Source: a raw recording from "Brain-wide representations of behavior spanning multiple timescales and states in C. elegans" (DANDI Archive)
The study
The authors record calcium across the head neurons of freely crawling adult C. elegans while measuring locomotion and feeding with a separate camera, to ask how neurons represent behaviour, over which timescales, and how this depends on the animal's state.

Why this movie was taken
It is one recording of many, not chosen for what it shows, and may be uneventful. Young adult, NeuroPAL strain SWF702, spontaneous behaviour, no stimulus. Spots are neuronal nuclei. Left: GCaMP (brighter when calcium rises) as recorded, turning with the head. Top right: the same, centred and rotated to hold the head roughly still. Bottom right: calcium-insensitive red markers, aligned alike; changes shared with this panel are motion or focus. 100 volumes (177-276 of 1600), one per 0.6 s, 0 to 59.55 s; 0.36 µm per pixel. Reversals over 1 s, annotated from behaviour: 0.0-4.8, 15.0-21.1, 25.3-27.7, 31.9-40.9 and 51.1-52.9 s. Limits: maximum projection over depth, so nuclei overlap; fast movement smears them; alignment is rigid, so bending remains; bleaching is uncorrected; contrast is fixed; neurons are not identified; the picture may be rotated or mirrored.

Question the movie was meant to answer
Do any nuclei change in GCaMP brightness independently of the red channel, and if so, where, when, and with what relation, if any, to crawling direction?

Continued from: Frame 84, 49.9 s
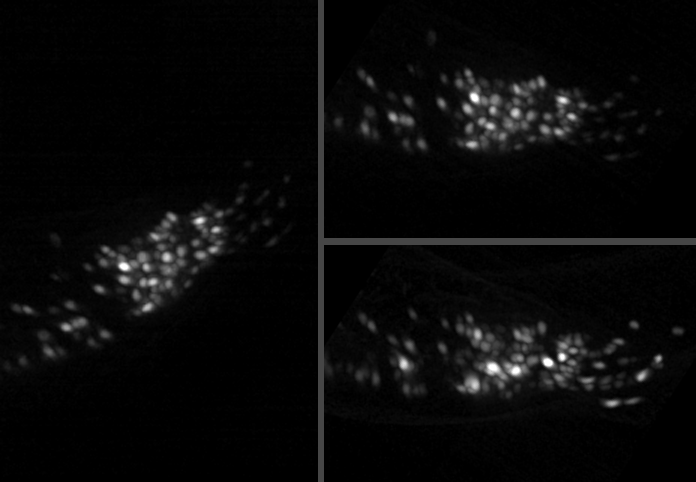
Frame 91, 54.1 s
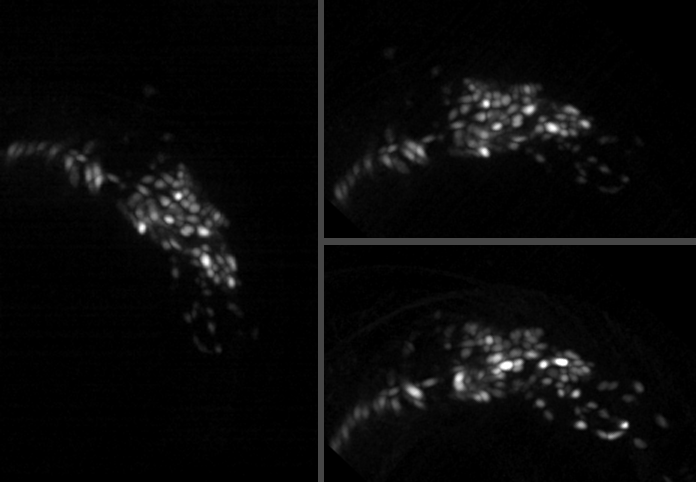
The worm makes a brief fifth reversal (51.1–52.9 s), then goes into another ventral turn. Its head swings about 25° dorsally by 50.5 s, then pivots roughly 105° ventrally from 51.1 to 54.1 s. The nose is already bent ventrally by 52.9 s, and the curl deepens through nose, ganglia and cord after backing ends, so active ventral contraction is probably added to passive realignment, as at 40.9–42.1 s.

The anterior candidate is dim while the worm backs (51.7–52.3 s), doubles by 52.9 s as the nose curls and keeps rising to 54.1 s, with a much smaller red change. It has now brightened in the turn after all five reversals, a firmer association than either crawling direction gives.

The posterior dorsal nucleus stays very bright in GCaMP to 51.1 s, drops to moderate by 51.7–52.9 s and recovers by 53.5 s. Its forward link gains support, although smear contributes to the fall. The anterior dorsal edge nucleus stays prominent at 51.7 s, then falls in the turn.

The posterior ventral edge nucleus regains prominence by 52.9 s and is among the strongest at 53.5–54.1 s. This recurrence favours a late-reversal and ventral-turn association, though not an exclusive one, and part of this rise is shared with red. The close pair shows no clear rise during this short reversal.

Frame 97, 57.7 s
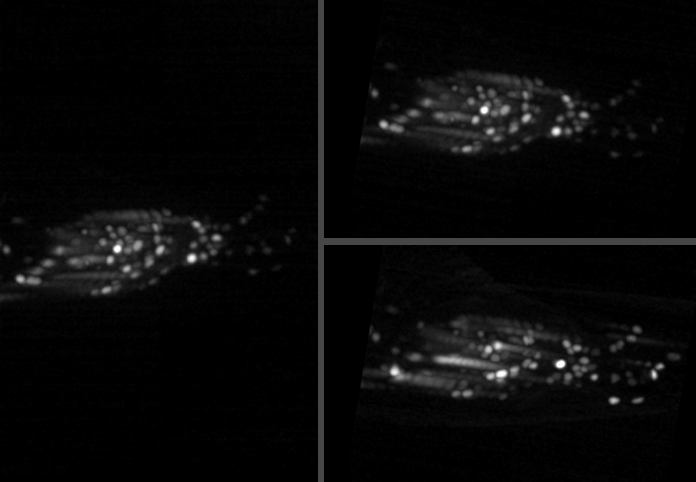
The worm ends its ventral turn and resumes forward crawling with a large dorsal head bend. The head rotates a little more ventrally to 54.7 s, then about 90–100° dorsally by 57.7 s. The ventral curl is gone by 55.3 s, and by 55.9–56.5 s both nose and cord angle dorsally, so dorsal neck muscle probably takes over. A body segment, probably the worm's own, lies ventral to the head through 56.5 s, as in an omega-like turn. At 57.7 s, lengthwise streaks beside compact nuclei suggest a lurch during part of the volume; its direction is unresolved.

The posterior ventral edge nucleus loses GCaMP dominance as the curl relaxes, which fits its turn association, although smear confuses 56.5 s. What appears to be the posterior dorsal nucleus stays prominent through the swing with only moderate red, supporting its forward link. The anterior candidate also remains among the strongest, apart from its bright red neighbour, further evidence against a reversal signal.

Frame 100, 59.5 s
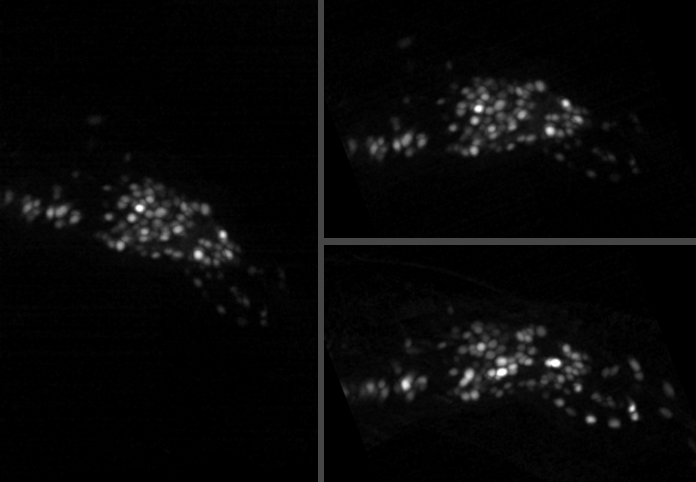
The worm is crawling forward and replaces its dorsal head bend with a ventral one. The ganglia tilt about 10–15° further dorsally by 58.3 s, then pivot ventrally by roughly 45–50° by 59.5 s. The nose has lost its dorsal angle by 58.3 s and curls ventrally first, while the cord still trails behind. This front-before-rear order, opposite to that in the reversals, fits active ventral neck contraction starting a forward wave.

The posterior dorsal nucleus stays strongest in GCaMP through both bends with only moderate red, so head angle explains its brightness poorly and its forward link strengthens. The anterior candidate also stays bright. The posterior ventral edge nucleus remains unremarkable despite this new ventral bend, favouring deep turns over ventral bending alone. The anterior dorsal edge nucleus becomes more prominent without a clear red gain, probably rising calcium, though roll could contribute.

Over the minute, some nuclei therefore change independently of red, but none tracks crawling direction without exception.

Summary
Head neurons of the worm exchange signals in the nerve ring and drive neck and body muscle, while nuclear GCaMP reports each cell's calcium, slowly. Over 59.5 s the worm alternated forward crawling with five annotated reversals, and every reversal led into a ventral head turn of roughly 90–120°. Late in the second and fourth (18.0–19.2 and 37.3–39.7 s), bends reached the cord before the head, which fits a headward wave dragging the head along the body's path. Ventral turning at 40.9–42.1 s and forward bending at 58.3–59.5 s began at the nose, so neck muscle probably contracted actively.

Activity shifted between a few nuclei. The posterior ventral edge nucleus rose late in the first reversal, stayed high from about 18 to 48 s, and rose again at 52.9–54.7 s. An anterior nucleus peaked in the turn after each reversal. A close central pair brightened in the second and fourth reversals. A posterior dorsal nucleus dimmed in reversals and dominated most forward runs. Identities remain unknown.

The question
Yes: some nuclei change two- to threefold in GCaMP with much smaller red changes. They lie at the ventral and dorsal rear and in the middle of the posterior cluster, and at the ventral rear edge of the anterior cluster.

Relation to direction is real but imperfect. The posterior dorsal nucleus is typically twice as bright in forward crawling as in reversal, and it fell in the first reversal (0–3.6 s), the second, the fourth and briefly the fifth; but it recovered slowly after long reversals and jumped once during backing (39.1 s). The anterior nucleus follows post-reversal turns (peaks at 6.0, 23, 30, 43.9 and 55 s), though it also rose modestly around 14–17 s and stayed bright to the end. The ventral nucleus and the pair span both directions. Overlap, roll, display clipping of the brightest nuclei and only five reversals limit this.

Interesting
1. Two nuclei may belong to a reversal-to-turn sequence: the posterior ventral edge nucleus rises late in reversals and outlasts them, and the anterior one peaks in the turn. In other recordings of this strain RIV rises at the very end of reversals, peaks in ventral turns and stays high for about 10 s of the following run (PMC11326294). The calcium changes are fairly secure, the identities are not. NeuroPAL identification, regression on curvature over all 1600 volumes, and silencing would test this.

2. The central pair was recruited in the 6 s and 9 s reversals but not the 1.8 s and 2.4 s ones, and its front member stayed bright for 3 s or more afterwards. Calcium there could reflect reversal length or a slower internal state. Confidence is low, with two clear episodes. Comparing many long and short reversals, with sensor decay removed, would test it.

3. The third and fourth reversals began with a body segment, probably the worm's own, close to the head, so self-touch might trigger backing. This is speculative: contact was unresolved, and similar passes at 44–45 and 55–56.5 s brought no reversal. The behaviour camera could measure nose-to-body distance, and reversal rates near self-contact could be compared in nose-touch mutants.

